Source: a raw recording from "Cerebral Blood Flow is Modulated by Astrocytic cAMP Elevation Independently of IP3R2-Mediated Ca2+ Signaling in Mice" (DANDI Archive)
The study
The authors ask whether raising cAMP in mouse cortical astrocytes changes blood vessel diameter, and whether this needs calcium release through the IP3 receptor type 2 (IP3R2). AAV delivers bPAC, an enzyme that makes cAMP under blue light, to astrocytes.

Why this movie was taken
It is one of many recordings comparing IP3R2 knockout and wild-type mice; it was not chosen for what it shows and may be uneventful. An awake female IP3R2 knockout, about 16 weeks old, with astrocytic bPAC is filmed from above the somatosensory cortex with a one-photon macroscope. Albumin-mScarlet labels plasma, so surface vessels are bright; cAMP and calcium are not shown. Left: fluorescence. Right: smoothed change from the first 14 s, -5% (black) to +5% (white), grey none. Bright lines along both walls mean widening, dark lines narrowing, one of each movement. Blue light is on from 14.2 to 15.2 s; dimming of all vessels then is light leak. The clip is an excerpt, 0 to 89.4 s, 150 frames 0.6 s apart, each averaging 3 raw frames. Small sideways shifts were corrected and broad brightness changes divided out; remaining slow, even brightening may come from bleaching. Scale not recorded.

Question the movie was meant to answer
In a mouse lacking IP3R2, does vessel diameter change after the blue-light pulse, and if so, in which vessels, in which direction and when?

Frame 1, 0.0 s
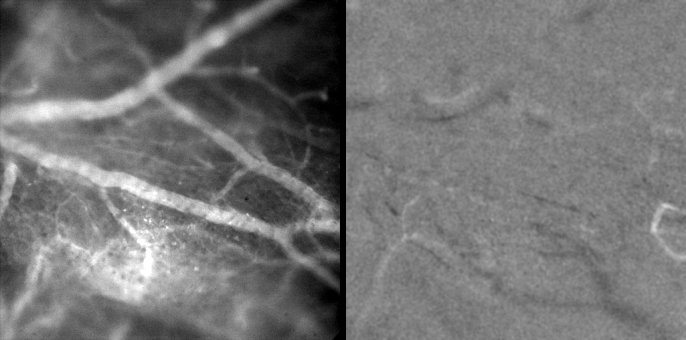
The system is the neurovascular unit of somatosensory cortex in an awake mouse. Pial arterioles, wrapped in contractile smooth muscle, set their own diameter and feed penetrating branches; thinner-walled veins drain the tissue and change calibre less. Astrocyte endfeet sheathe vessels within the cortex and contribute to the glia limitans beneath the pial ones, so their signals can reach mural cells. Here bPAC will raise astrocytic cAMP for about a second of light. Because IP3R2, the main route for calcium release from astrocyte stores, is absent, any later diameter change would have to arise without it.

Plasma albumin-mScarlet outlines two broad trunks that converge at one end and fork at the other, a diagonal vessel between them, and finer branches. The label alone cannot say which are arteries and which are veins. Orientation is not recorded, so "lateral" here means only toward the trunks' forked ends, and "medial" toward where they converge.

No light has been given, so this is the resting state, and it is not perfectly static. A thin looping segment near the lateral ends of the trunks is brighter than its 14 s average, as is, more weakly, a forked vessel on the opposite side. Red cells exclude labelled albumin, so these vessels may be carrying more plasma-rich blood, may be slightly wider, or may have shifted in focus; one frame cannot separate these. The paired light and dark arcs at the upper trunk look more like slight displacement. The large trunks show no paired wall lines, so they sit near baseline calibre.

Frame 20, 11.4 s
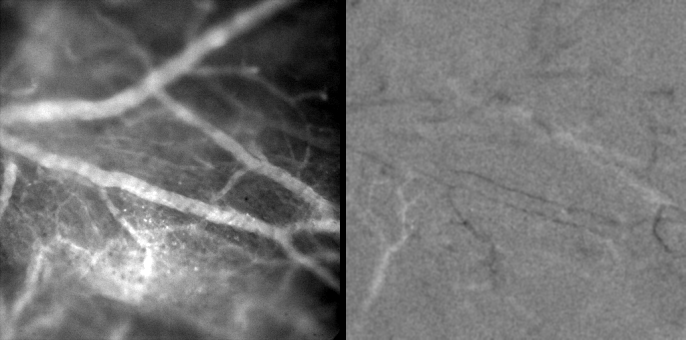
The resting trunks change calibre together before any light is given. At 0.6 to 1.2 s paired bright lines run along both walls of both trunks, joined by the upper side branch, the descending branch and the lateral forks; the trunks are then about 6 to 7% wider than baseline, and most of this is gone by 1.8 s. Smaller shared swings follow: 1 to 3% wider around 3.0 to 3.6 s and again at 6.6 s, and about 2% narrower at 4.8, 7.8 and 11.4 s. The diagonal vessel hardly takes part. Such synchrony in differently oriented vessels suggests a shared drive, perhaps spontaneous vasomotion, arousal, small movements or distending pressure, rather than separate local adjustments.

The fine vessels follow their own course. The looping segment, bright at 0 and again at 3.6 s, is dark by 9.6 and 11.4 s, and the forked vessel on the opposite side goes bright, dark at 6 to 7.8 s, then bright again. Changing red-cell content in thin vessels would explain this at least as well as changing calibre. The upper trunk's opposed bright and dark edges at 6 s indicate displacement.

bPAC is still unlit, so these fluctuations set the background: a light response must be larger, longer or more consistent than a brief 6 to 7% widening.

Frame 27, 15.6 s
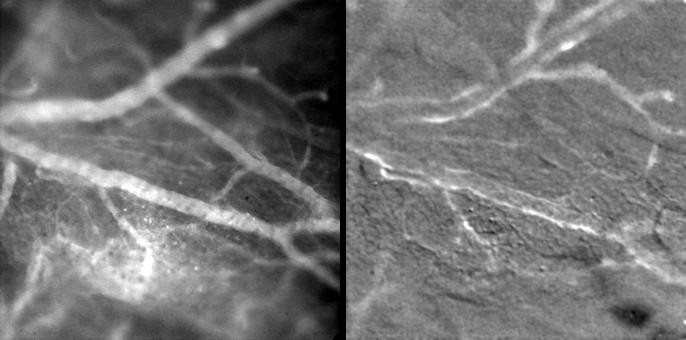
Several vessels now widen together, about 1.4 s after light onset. At 15.6 s both walls of the upper trunk carry bright lines and it is about 10% wider than baseline; its lateral side branch brightens along its length. The lower trunk, about 5 to 8% wider, brightens more along one wall, as does its descending branch. At 15.0 s there is only a hint of this, strongest in the side branch. The diagonal vessel between the trunks stays nearly unchanged.

Light-driven cAMP in astrocytes could be relaxing mural cells without IP3R2, and it could be fast enough: in neurons, bPAC-driven cAMP currents peak about 1.2 s after light [PMC8522238]. The cause is still ambiguous. The tissue between the vessels takes on an embossed texture from 15.0 s and a dark patch appears beyond the lateral forks at 15.6 s, so the brain is shifting, and the lopsided lines on the lower trunk fit some added displacement. The awake mouse may have reacted to the light, since movement and arousal dilate arterioles. Blue light itself can also relax arteriolar smooth muscle in mice carrying no light-sensitive protein [PMC5290324].

At 12.0 s both trunks, the descending branch and the upper side branch had narrowed or darkened together, the trunks by about 3 to 4%, recovering by 12.6 s, so shared baseline swings continued up to the light.

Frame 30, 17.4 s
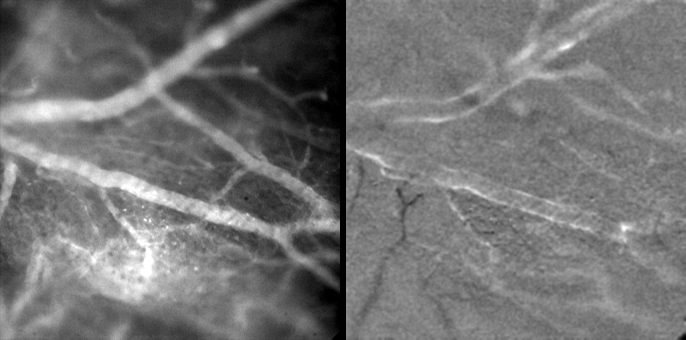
Both trunks genuinely widen, but the response peaks quickly and is already waning. At 16.2 s, about 2 s after light onset, paired bright lines run along both walls of the upper trunk and much of the lower one, the lower trunk's lateral forks brighten, and the embossed tissue texture has eased. The upper trunk is then about 16% and the lower about 12 to 13% wider than baseline, roughly twice the largest swing before the light, with no matching blur of its walls, so neither displacement nor defocus explains it. By 17.4 s the excess has roughly halved and the upper side branch has dimmed toward baseline. The diagonal vessel still barely responds, changing by no more than 1 to 2%, so it may be a vein or have different tone.

Mural cells were probably relaxed briefly, without IP3R2. Arousal, pressure during movement or a direct effect of blue light on smooth muscle could do this as readily as cAMP. Astrocytic cAMP would probably act for longer: bPAC-driven cAMP currents in neurons take about 10 s to fall by half [PMC8522238].

Meanwhile a small forked vessel below the lower trunk darkens, partly at 16.8 s and clearly at 17.4 s, as it also did before the light, so it probably carries more red cells or has lost plasma volume.

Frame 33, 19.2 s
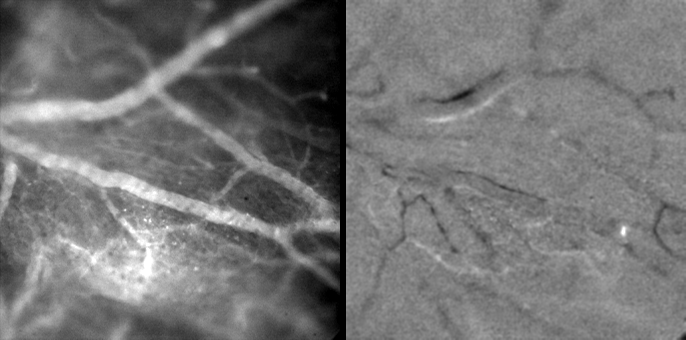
The trunk widening fades out over about 5 s from light onset, while several finer vessels dim. Both trunks still have faint paired bright lines at 18.0 s and remain 4 to 6% wide; the upper is still about 3 to 4% wide at 18.6 s, and both are at baseline by 19.2 s. At that time the upper trunk's bend has one dark and one bright wall, and part of the lower trunk shows a weaker version of the same pattern, which fits a sideways shift better than constriction.

The small forked vessel, already dark at 17.4 s, stays dark as the signal extends along its other limb in beaded segments. The lateral loop darkens progressively from 18.0 s, and the upper side branch passes from bright through baseline to dark. Beaded darkening of thin vessels suggests red-cell-rich blood replacing labelled plasma. Some constriction of arteriolar branches is possible but not established, and the fork and loop also darkened before the light.

Rebound tone after dilation, changing red-cell content or movement could each underlie this dip; none would need IP3R2, and nothing here reports cAMP.

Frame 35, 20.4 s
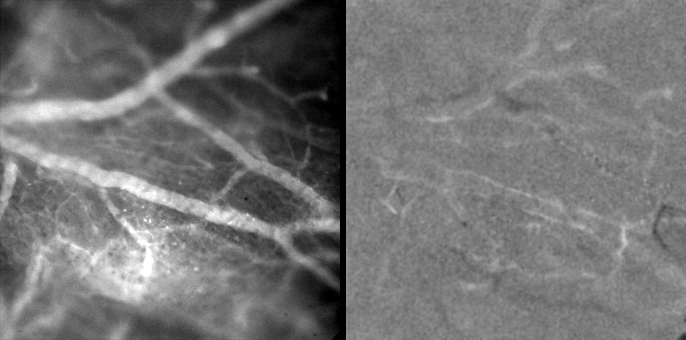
The fine-vessel dimming mostly reverses, and the trunks widen slightly about 6 s after light onset. The upper side branch, dark at 19.2 s, is faintly bright by 19.8 s and clearly bright at 20.4 s. The small forked vessel stays dark through 19.8 s, then returns to baseline, with part of it brighter. At 20.4 s thin bright lines run along both walls of much of the lower trunk, which is 3 to 4% wider than baseline, and a short branch near its lateral fork, the site of a bright spot at 19.2 to 19.8 s, brightens along its length. The upper trunk's opposed edges largely fade as the tissue settles, leaving a weak bright wall and at most 2% widening.

The dip was therefore brief, not sustained constriction; only the lateral loop remains dark. Such quick, near-synchronous reversal probably reflects blood content, pressure, movement or focus as much as changing smooth-muscle tone. The renewed widening is no larger than the swings seen before the light, so it gives little support to a slower cAMP-driven dilation.

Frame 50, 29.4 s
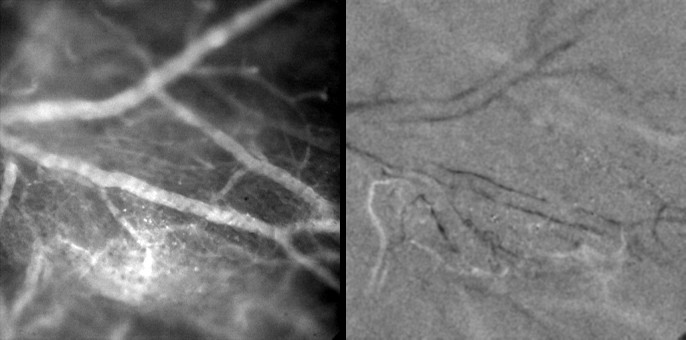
The surface trunks swing between slightly wide and slightly narrow, ending in a coordinated narrowing about 15 s after light onset. The small widening at 20.4 s does not last. Both trunks are about 2 to 4% narrow at 21.6 s, widen together by about 3 to 5% at 24.0 s, when bright lines return along them, and narrow by about 2% at 25.2 s and 2 to 3% at 27.6 s. By 29.4 s paired dark lines are clear on both trunks, which are 3 to 5% narrower than baseline. Paired lines in two differently oriented trunks argue against displacement. The descending branch and part of the small forked vessel darken too, so smooth muscle may be contracting or distending pressure falling.

By contrast, a thin vessel medial to the forked one brightens from 23.4 s and stays bright, so it has probably filled with plasma-rich blood, widened or come into better focus. The lateral loop, dark through 27.6 s, begins to recover.

The narrowing needs no IP3R2, but cAMP is not established as its cause. It is only slightly deeper than the 3 to 4% dip at 12.0 s before the light, and the repeated reversals resemble ongoing vasomotion.

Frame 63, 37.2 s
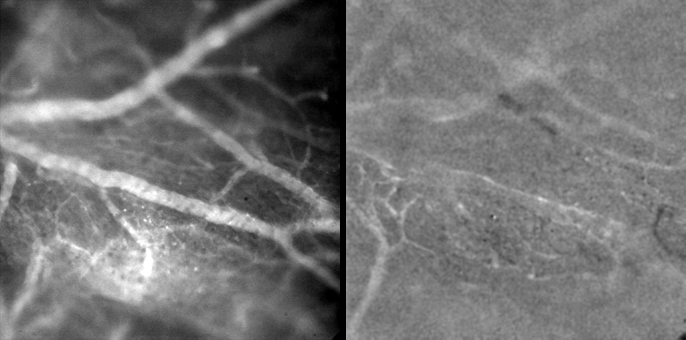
The trunk narrowing is not sustained: within about 1.2 s both trunks return near baseline and then drift through only weak changes. Both are 2 to 3% narrow at 33.0 s, with paired dark lines on the lower trunk fading through 36.0 s. At 37.2 s both trunks are slightly wider, by 1 to 2% over most of their length and about 5% near the lower trunk's lateral end. The bright line lies mainly on the lower trunk's upper wall, and the diagonal vessel has opposed bright and dark edges, so displacement adds to this small widening.

The fine vessels change quickly and independently. The small forked vessel is dark in beaded segments at 30.6 s, near baseline at 31.8 s, dark again by 34.8 s, and bright at 37.2 s along with neighbouring branches. Short segments elsewhere flash bright. These vessels are probably exchanging red-cell-rich for plasma-rich blood rather than repeatedly narrowing.

The lateral loop remains dark, so its apparent recovery at 29.4 s did not hold. Twenty-two to twenty-three seconds after the light, no sustained, IP3R2-independent trunk response is evident.

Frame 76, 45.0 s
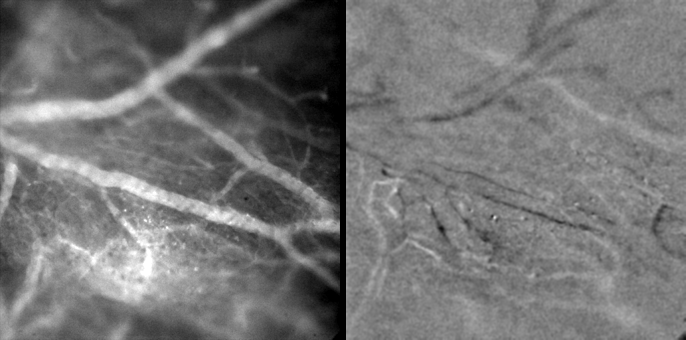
The trunks narrow together again about 31 s after light onset, after a run of weaker shared reversals. Both are 2 to 3% narrow at 38.4 s, at or slightly above baseline at 39.6 s, narrow again at 40.8 s, slightly wide at 42.0 s and 2 to 3% narrow at 43.2 s. At 45.0 s both walls of both trunks are clearly dark and the trunks are 3 to 5% narrower than baseline, about as much as at 29.4 s. Shared narrowing in two orientations again points to mural contraction or a fall in distending pressure, but its return every few seconds resembles vasomotion or behavioural state more than one cAMP-driven response. The diagonal vessel follows none of these swings; only a slow narrowing of about 2 to 3% has built up in its lateral part.

A dim, probably deeper vessel crossing the upper trunk has been brighter than at the start since about 25 s, with fluctuations, and remains so at 45.0 s. Because it brightened slowly while other fine vessels also acquired lasting offsets, drift or refocusing is at least as likely as widening.

The thin vessel medial to the fork stays bright and the lateral loop dark, while the fork keeps fluctuating. These lasting offsets need no IP3R2.

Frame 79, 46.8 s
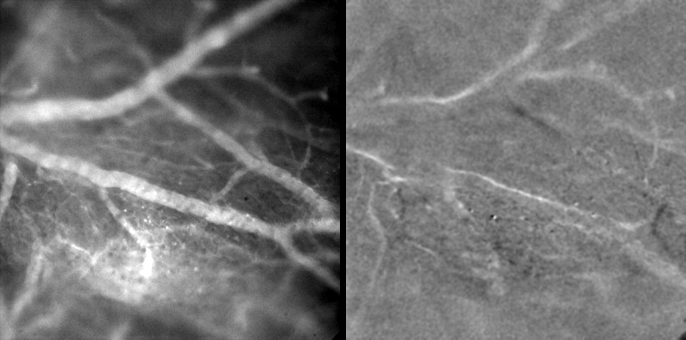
The coordinated trunk narrowing ends within about 1.8 s, and the vascular bed rebounds to widening about 33 s after light onset. The recovery is uneven in appearance. At 45.6 s the dark lines persist mainly along one wall of each trunk. At 46.2 s the upper trunk has one bright and one dark wall, which indicates displacement. By 46.8 s the dark wall has cleared and the opposite wall is strongly bright, while the lower trunk has one strong bright wall and a faint partner laterally. Both trunks are then about 3 to 5% wider than baseline, so a modest real widening combines with a sideways shift.

The upper side branch, the lower trunk's lateral forks and the top of the descending branch brighten too, and the forks and descending branch widen by about 6%, so the widening is shared. The proximal diagonal vessel stays dark and the lateral loop remains partly dark.

The deeper crossing vessel loses some of its brightness as the trunks shift, which suits a change of focus or position. The quick swing from narrow to wide in the trunks probably reflects movement, pressure or vasomotion rather than a delayed cAMP effect.

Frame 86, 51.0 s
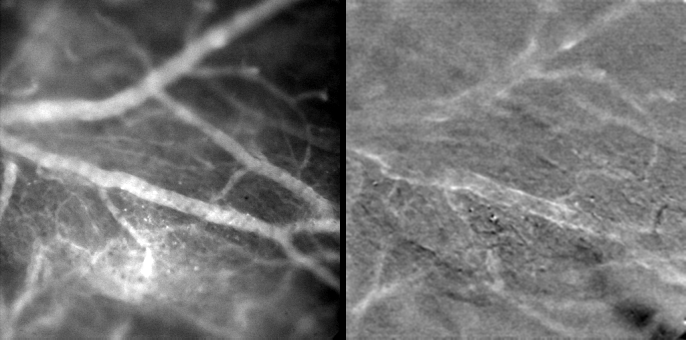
The trunks hold a modest shared widening for about 2.4 s, relax, and then widen again as the brain moves, about 37 s after light onset. From 46.8 to 49.2 s both stay about 3 to 6% wider than baseline; a sideways shift of the cortex places most of the brightness on one wall of each, but does not itself account for the widening. By 49.8 s both return almost to baseline within one frame. At 50.4 s streaked tissue texture and a dark patch beyond the lateral forks appear, probably because the mouse moves and the cortex shifts or tilts. By 51.0 s both trunks are about 4 to 6% wider: the lower trunk shows bright lines along both walls, while the upper brightens more diffusely.

This sequence resembles the one at 15.0 to 16.2 s, including the dark patch, but occurs without light. That strengthens arousal or movement-linked pressure as explanations for the early dilation over astrocytic cAMP.

The small forked vessel, dark from 47.4 to 49.8 s, returns toward baseline as movement begins. The lateral loop stays dark but fades at 51.0 s, possibly through refocusing.

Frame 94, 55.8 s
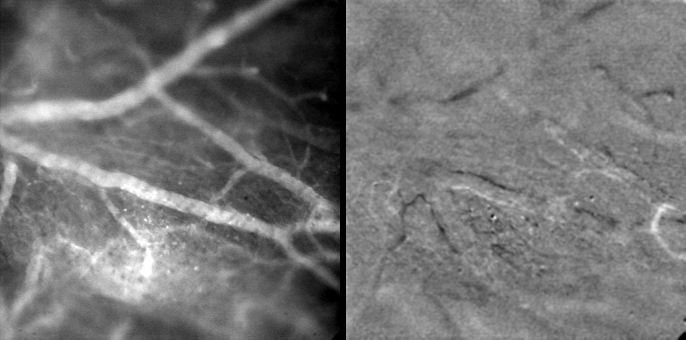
Both trunks now undergo a strong, coordinated widening without new light, probably as part of a movement- or arousal-linked response. Paired bright wall lines strengthen from 51.6 s to a peak at 52.8 to 53.4 s, about 39 s after the pulse began, when the trunks are about 10% wider than baseline, somewhat less than after the light. The wall positions and sharpness change little, so displacement or defocus cannot explain the widening. The upper side branch, descending branch and lateral forks join in, while the diagonal vessel again barely responds, much as after the light. In awake mice locomotion dilates pial arterioles within about a second [PMC7556878]. This repeat therefore weakens cAMP as the necessary cause of the early dilation, and shows that this bed can widen without IP3R2. The widening eases from 54.0 s, is still 3 to 6% at 55.2 s and is gone by 55.8 s, when uneven wall darkening fits a shift or slight narrowing.

The lateral loop, long dark, turns bright by 52.8 s and stays so after the trunks recover. It has probably refilled with plasma-rich blood or widened, so its earlier darkness was not merely drift. The small forked vessel darkens as the dilation ends.

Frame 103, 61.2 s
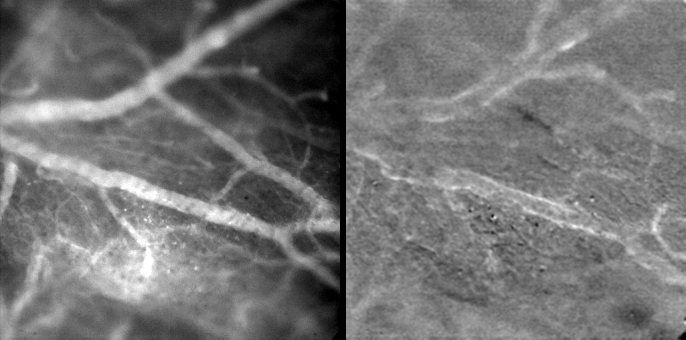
Both trunks widen again, abruptly, about 47 s after the light pulse, following a brief mild narrowing. The uneven wall darkening at 55.8 s fades as the tissue settles. At 59.4 s both walls of the lower trunk are dark and the upper trunk darkens weakly, but both are near baseline by 60.0 s. By 61.2 s paired bright lines run along both trunks, and the upper side branch and lateral forks brighten too. Shared widening in differently oriented vessels fits relaxed smooth muscle or higher pressure. Streaked tissue and a new dark patch suggest movement, so refocusing may add to the brightening, including that within the lower trunk. This third widening, again without new light, favours behavioural state over delayed cAMP.

The proximal diagonal vessel darkens from 57.6 s and stays dark while the trunks widen. The darkening lies across its lumen rather than along paired walls, so it probably carries more red cells and less labelled plasma. The small fork returns to baseline by 57.6 s, while the lateral loop stays bright, though it weakens around 59.4 to 60.0 s.

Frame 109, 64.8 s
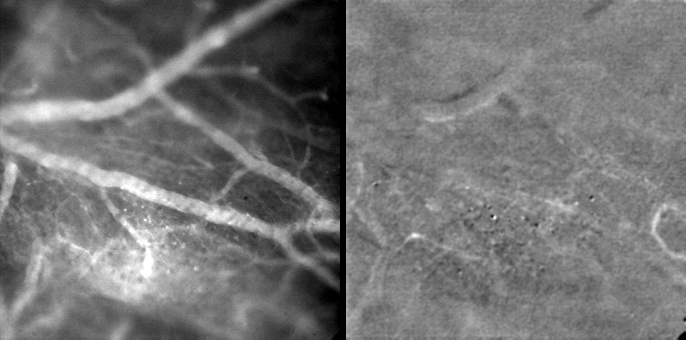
The third widening lasts about 3 s and then collapses within a single 0.6 s step, about 50 s after the light pulse. Paired wall lines weaken at 62.4 to 63.0 s amid streaked tissue, but return sharply along the lower trunk at 63.6 and 64.2 s as the tissue calms, so refocusing alone cannot explain the widening. By 64.8 s the lower trunk is near baseline, and the upper trunk's opposed dark and bright walls indicate a sideways shift.

So fast a fall is hard to attribute to smooth-muscle contraction alone. Pressure on the vessels probably dropped, perhaps as a movement ended; passive distension would also suit thin-walled veins, leaving the trunks' identity open. Slow astrocytic cAMP signalling is a poor fit.

The proximal diagonal vessel's dark segment fades and ends up nearer its junction, consistent with changing red-cell content. The small forked vessel brightens as the trunks recover, whereas it darkened after the previous dilation, so it is not consistently coupled to them. The lateral loop stays bright.

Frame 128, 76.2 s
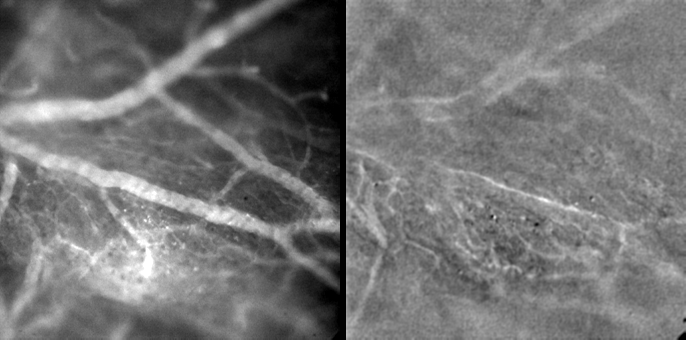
The two trunks narrow together and then widen together again about 58 to 62 s after the light pulse. Both are about 4% narrower than baseline at 67.2 s, stay 2 to 3% narrow through 69.0 s, and after a brief return are 3 to 4% narrow again at 70.8 to 71.4 s. The paired dark lines are easier to see on the lower trunk, while slight movement leaves the upper trunk with one dark wall, but their calibre follows the same course. Shared tone or distending pressure is therefore likelier than separate local control.

By 72.6 s both have widened by a few per cent. They fall back by 73.8 s and widen again at 75.6 to 76.2 s, by about 3 to 4% in the upper trunk and 4 to 7% in the lower, along with the upper side branch. The lower trunk brightens mainly along one wall because a shift accompanies the widening.

The lateral loop's brightness ends by 68.4 s, returns briefly around 71.4 s and is gone by 73.8 s, and one limb of the small fork darkens, while the thin medial vessel stays bright. Fine vessels below the lower trunk also brighten, through plasma filling or a focus change. No delayed, lasting response to cAMP emerges; continuing vasomotion and movement remain likelier.

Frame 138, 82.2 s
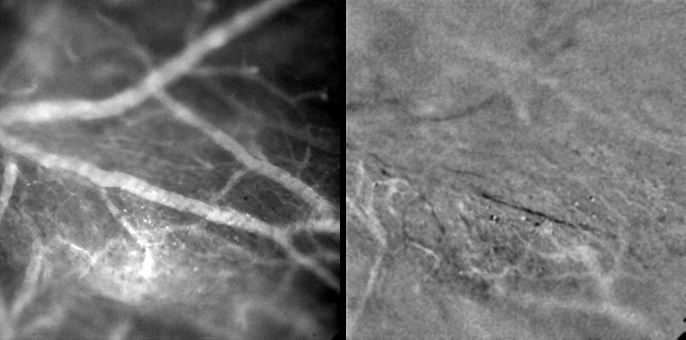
The shared widening at 76.2 s is over by 76.8 s, and the trunks then make small swings that end in another coordinated narrowing 68 s after the light pulse. The lower trunk's two walls look different: the lower wall is dark from 77.4 s, while the upper one brightens at 79.2 and 81.0 s and fades between. These opposed edges, matched at the upper trunk's bend at 81.0 s, mainly indicate cortical displacement, though the lower trunk is also about 3 to 5% wider at 79.2 s while the upper stays near baseline.

By 82.2 s both trunks are about 2 to 4% narrower than baseline. A shift on top of this makes one wall of each look much darker than the other, but the narrowing is nearly as large as those at 29.4 and 45.0 s. Mural contraction or a fall in distending pressure would explain it equally well.

The lateral loop brightens around 79.2 s and fades again, so its filling remains unstable. Broad, probably deeper vessels below the lower trunk brighten as fine ones blur, which suggests a focus change. The thin medial vessel stays bright. Nothing here suggests a late cAMP-driven response.

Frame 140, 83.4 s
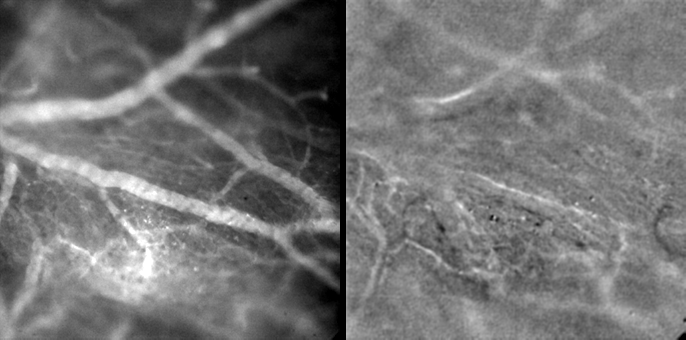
The narrowing at 82.2 s gives way within about 1.2 s, as the cortex shifts again and the lower trunk widens a little, 69 s after the light pulse. At 82.8 s the lower trunk still has one dark wall, while the upper trunk's bend shows opposed faintly bright and dark walls. By 83.4 s both trunks are bright along the same side and weakly dark opposite, amid embossed tissue, which fits displacement. The lower trunk is about 3 to 4% wider than baseline and its descending branch about 6%, while the upper trunk has only returned to baseline. Whether smooth muscle relaxed or pressure rose cannot be told from so small a change.

The upper side branch and the deeper vessel crossing near its origin brighten together, while the broad, probably deeper vessels below the lower trunk partly fade, so a focus change could contribute.

The lateral loop darkens abruptly at 83.4 s, through less labelled plasma, narrowing or movement; its filling remains erratic. The thin medial vessel stays bright. This renewed reversal fits movement and ongoing vasomotion better than sustained cAMP-driven tone.

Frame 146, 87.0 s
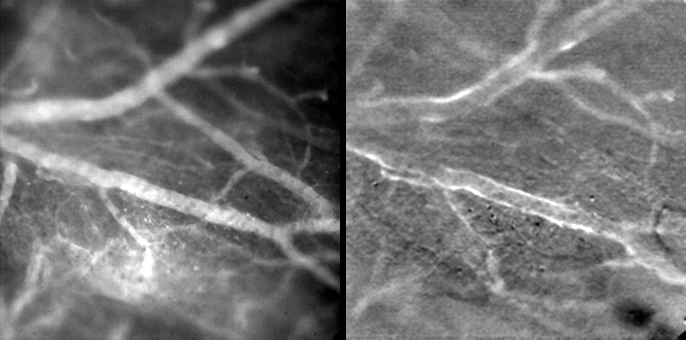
Both trunks widen sharply together, about 73 s after light onset, in another large widening that begins without new light. From 83.4 to 85.8 s they stay within a few per cent of baseline, with small shifts from side to side. At 86.4 s both are already about 3 to 6% wider, before the tissue texture changes, and by 87.0 s paired bright lines run along both, now about 7 to 12% wider, joined by the upper side branch, the descending branch and the lateral forks. Relaxed smooth muscle or higher distending pressure would explain this. Embossed tissue and the dark patch beyond the lateral forks return at 87.0 s, as at 50.4 and 61.2 s, so the mouse has probably moved; arousal or pressure is likelier than late cAMP.

The proximal diagonal vessel again does not join in, and the lateral loop stays dark.

The thin medial vessel loses most of its brightness within the last frame, so its long-lasting offset may partly reflect focus or position.

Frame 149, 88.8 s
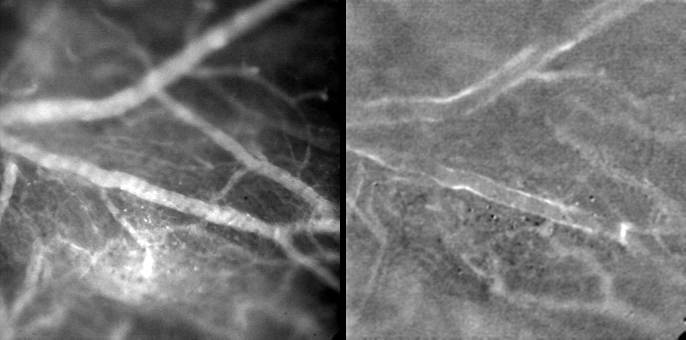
This widening peaks at 87.6 to 88.2 s and is waning by 88.8 s, about 75 s after light onset. At its peak both trunks are about 13 to 17% wider than baseline, at least as much as after the light. The dark patch fades as the tissue settles, yet paired wall lines strengthen along both trunks, so refocusing cannot account for it. By 88.8 s the excess has fallen to about 6 to 7% and the lateral forks are nearly at baseline. Without new light, brief mural relaxation or raised pressure linked to movement is likelier than late cAMP.

The lateral loop turns from dark to bright by 88.2 s, then fades, so its darkness at 87.0 s was probably partly positional. A bright band crosses the lower trunk at its lateral fork at 88.8 s, at the same site as the spot at 19.2 to 19.8 s and later flashes, so it is probably a small joining or crossing vessel that fills intermittently with plasma. The diagonal vessel and deeper ones below the lower trunk brighten faintly as the trunks recover, through later filling or refocusing.

In this IP3R2 knockout, widening followed the pulse once, but unlit episodes as large leave it unattributed to cAMP.

